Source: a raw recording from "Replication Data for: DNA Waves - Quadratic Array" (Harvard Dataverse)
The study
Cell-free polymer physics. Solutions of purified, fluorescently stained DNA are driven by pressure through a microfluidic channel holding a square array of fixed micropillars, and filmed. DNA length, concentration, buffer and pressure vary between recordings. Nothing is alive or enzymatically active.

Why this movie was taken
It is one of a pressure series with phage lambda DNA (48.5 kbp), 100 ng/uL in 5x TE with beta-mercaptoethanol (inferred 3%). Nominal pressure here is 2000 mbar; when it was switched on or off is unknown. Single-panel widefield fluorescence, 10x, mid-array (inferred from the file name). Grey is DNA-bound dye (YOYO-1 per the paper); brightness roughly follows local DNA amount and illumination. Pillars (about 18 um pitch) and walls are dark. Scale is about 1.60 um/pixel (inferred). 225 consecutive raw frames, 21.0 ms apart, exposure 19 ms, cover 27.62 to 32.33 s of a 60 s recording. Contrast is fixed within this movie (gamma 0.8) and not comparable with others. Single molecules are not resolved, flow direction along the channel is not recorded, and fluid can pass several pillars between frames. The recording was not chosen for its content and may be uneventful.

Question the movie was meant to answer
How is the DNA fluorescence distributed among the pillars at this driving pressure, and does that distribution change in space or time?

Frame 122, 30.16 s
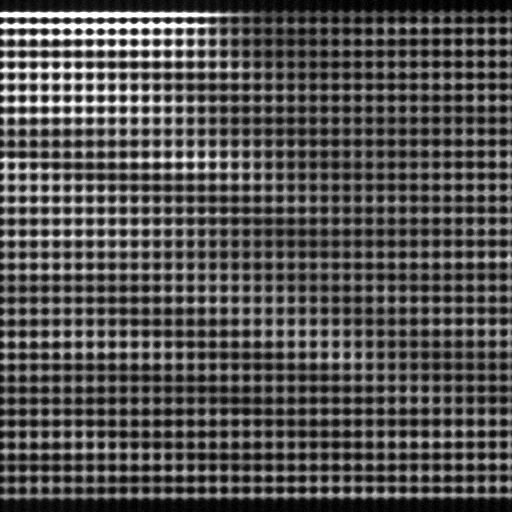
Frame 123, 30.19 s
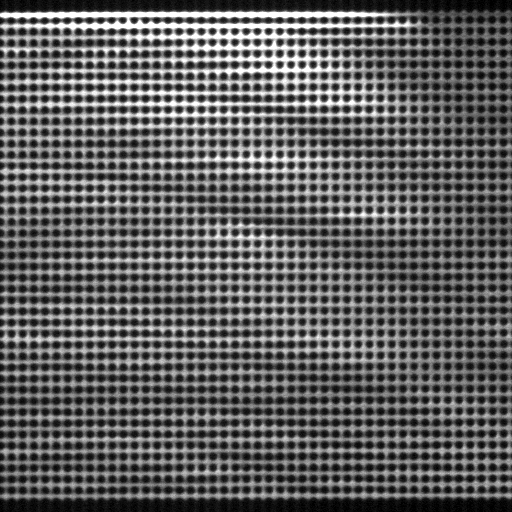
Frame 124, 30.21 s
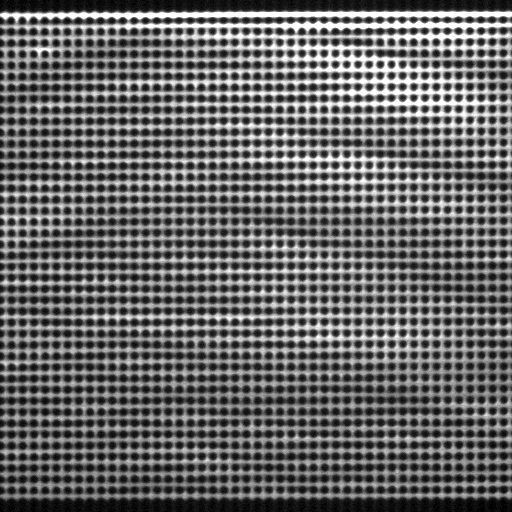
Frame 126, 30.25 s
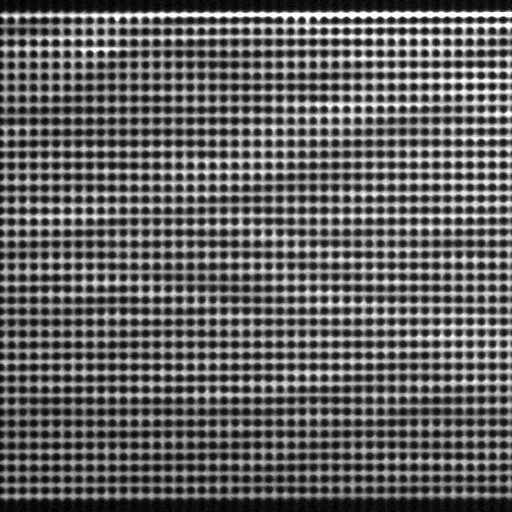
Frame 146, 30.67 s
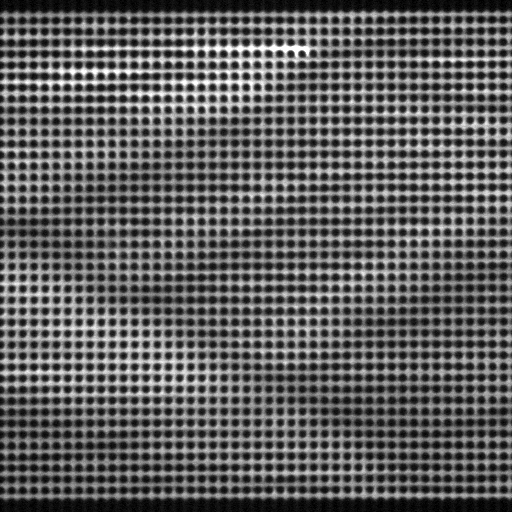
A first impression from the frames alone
DNA enters and leaves the sheltered gaps as a travelling state that can separate from local enrichment. Frames: inside the bands (30.71, 30.90, 30.96, 31.03 s) gaps are nearly as bright as lanes. Just upstream the gaps are dark between thin lane streaks, and the boundary steps from lane to lane. At 30.00-30.10 s an earlier note measured gaps about 1.2-1.3 times richer than usual between lanes about 15% poorer, with no rich solution present. Extra DNA arriving should brighten both sites, so this points to a change in how lanes exchange with gaps. Known: related square arrays hold and shed DNA in vortices in these gaps. Inference: the band is a moving switch in local flow state (vortices, slowed flow or tilted streamlines), and DNA concentration partly follows it. The decoupling in depleted solution is the least expected part.

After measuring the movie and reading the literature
DNA waves fill sheltered gaps between pillars
When slanted DNA waves sweep through the pillar array, the sheltered spaces between pillars gain proportionally more DNA than the open lanes, and the filling leans in mirror-image ways for waves of opposite slope, even in a few faint streaks where the lanes are short of DNA.

No flow velocity was measured and the source paper could not be opened, so the mechanism and strict novelty are untested.

A DNA solution flows past a square array of pillars. Sheltered gaps lie between pillars of the same row; open lanes lie between rows. The first reader proposed that gaps fill and empty as a travelling state that can part from local DNA enrichment.

The core holds. Inside the oblique bands of frames 153-163, gaps rise to 2.15 times their surroundings and lanes to 1.49. At equal lane brightness, held-out gaps can be ordinary (1.01) or rich (1.29), and no function of total intensity explains over 38% of the ratio's variance, though the ratio is reproducible (r=0.95). The reader's refutation condition is therefore not met.

The filling is handed. Where bands rise to the right, gaps fill from the lane above; where they fall, from the lane below. In frames 138-185 this holds in 16 of 16 band segments and 16,542 of 19,096 cells; segments of one band are not independent. Blur, contrast, clipping or averaging cannot create opposite tilt for opposite slopes, and pair averaging leaves it intact.

The surprising part, rich gaps in depleted solution, needs narrowing. Gaps as a whole became poorer (0.90). Rich gaps beside poor lanes occur in 109 of 6,552 positions in frames 114-121, against 2 of 85,995 at baseline, and held-out columns confirm them (gap 1.23-1.27). Yet lanes inside such streaks are 12% richer than neighbouring lanes, and the streaks share the handed tilt (6 of 6 segments). They look like weak waves on a diluted background (inference).

Lanes follow gaps by 0.35-0.88 frame, or 7-19 ms, in three band windows, but also at baseline (0.76) and at 1500 mbar (0.95), so the delay is not specific to strong waves. In the depleted window the pooled lag is zero within error (0.11+-0.16), although 21 of 25 blocks are positive. The delay cannot show that flow drives concentration.

Tilt and filling recur at 3000 mbar, weakly at 1500 mbar, and are absent at 116 and 41 mbar: two of four further movies, one per pressure. Tilted cross-flow and vortex storage cannot be separated here.

The nearest paper opened, PMC10893274, already describes DNA-poor gaps, accumulation and shedding in gap vortices, and left/right switching in quadratic arrays; PMC10603618 links waves to accumulation in vortices. What remains, relative to the text read, is separate accounting of gaps and lanes, filling side tied to wave slope, and streaks in dilute solution. Fast high-magnification imaging with tracer beads would test the mechanism.

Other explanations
1. Extra DNA brightens both sites in fixed proportion. Against: ratio differs at matched lane level and is poorly explained by lane or total. Below 3%.
2. Blur, background, gamma, clipping or averaging. Against: none gives opposite tilt for opposite slopes; pillar background is about 25 units against about 280 in gaps; effect survives gamma change and pair averaging. Widefield projection through the depth could alter magnitudes and hides flow along the optical axis. Below 3% as the cause.
3. Tilt only: streamlines carry lane fluid through the gap with no added storage. For: tilt is real and larger boxes shrink the excess. Against: the unselected field ratio stays at 1.13-1.17 with larger boxes. A check's in-streak values were selected on the ratio itself and are not independent evidence. About 30%; not separable from vortex storage at 10x.
4. Memory: gap vortices keep older, richer DNA while lanes are diluted. For: field gaps fall less than lanes in frames 117-121, and gaps differ in timing from lanes. Against as sole cause: the signal is oblique, tilted and has a local lane rise. About 30% as a contributor to the depleted frames.
5. Dye brightness changes with DNA stretching or orientation. No polarisation channel here; about 10% as a main contributor.

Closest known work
PMC10893274 (opened in part) is nearest: same lab, lambda DNA at 400 ug/mL, quadratic array. Same: DNA-poor gaps between pillars in the flow direction, cyclic accumulation and shedding in two vortices per gap, left/right switching of local flow, synchronised. Left as new relative to the text read: separate gap and lane accounting, one-sided filling tied to band slope by count, filled-gap streaks in diluted solution, and the lane delay.
PMC10603618 (opened in part): triangular pillars. Same: 'fairly abrupt accumulation of DNA in the vortices' with waves; local flow direction inside waves differs from bulk; left- and right-handed waves; vortices vanish just before a wave. Differs: pillar shape; no separate lane timing in the text read.
PMC9611613 (keyword passages only): waves in DLD arrays; no gap analysis in the passages read.
PMC6368571 (not opened, abstract): elastic waves between two obstacles; different geometry and readout.

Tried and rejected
General gap enrichment in depleted frames: rejected; field gaps fell. State confined to frames 114-163: rejected; weak tilted streaks occur at baseline. Lane delay as a feature of strong bands only: rejected; baseline shows it too. Clipping, gamma, background, repeated frames and pair averaging as cause: rejected. Pattern speed (about 3.4 mm/s for both sites in frames 152-163, near-zero best shift for gaps at baseline): not used, as fluid speed is unknown and frame aliasing is possible. First lag of 0.6 frame used unsymmetrised neighbours, replaced by checks.

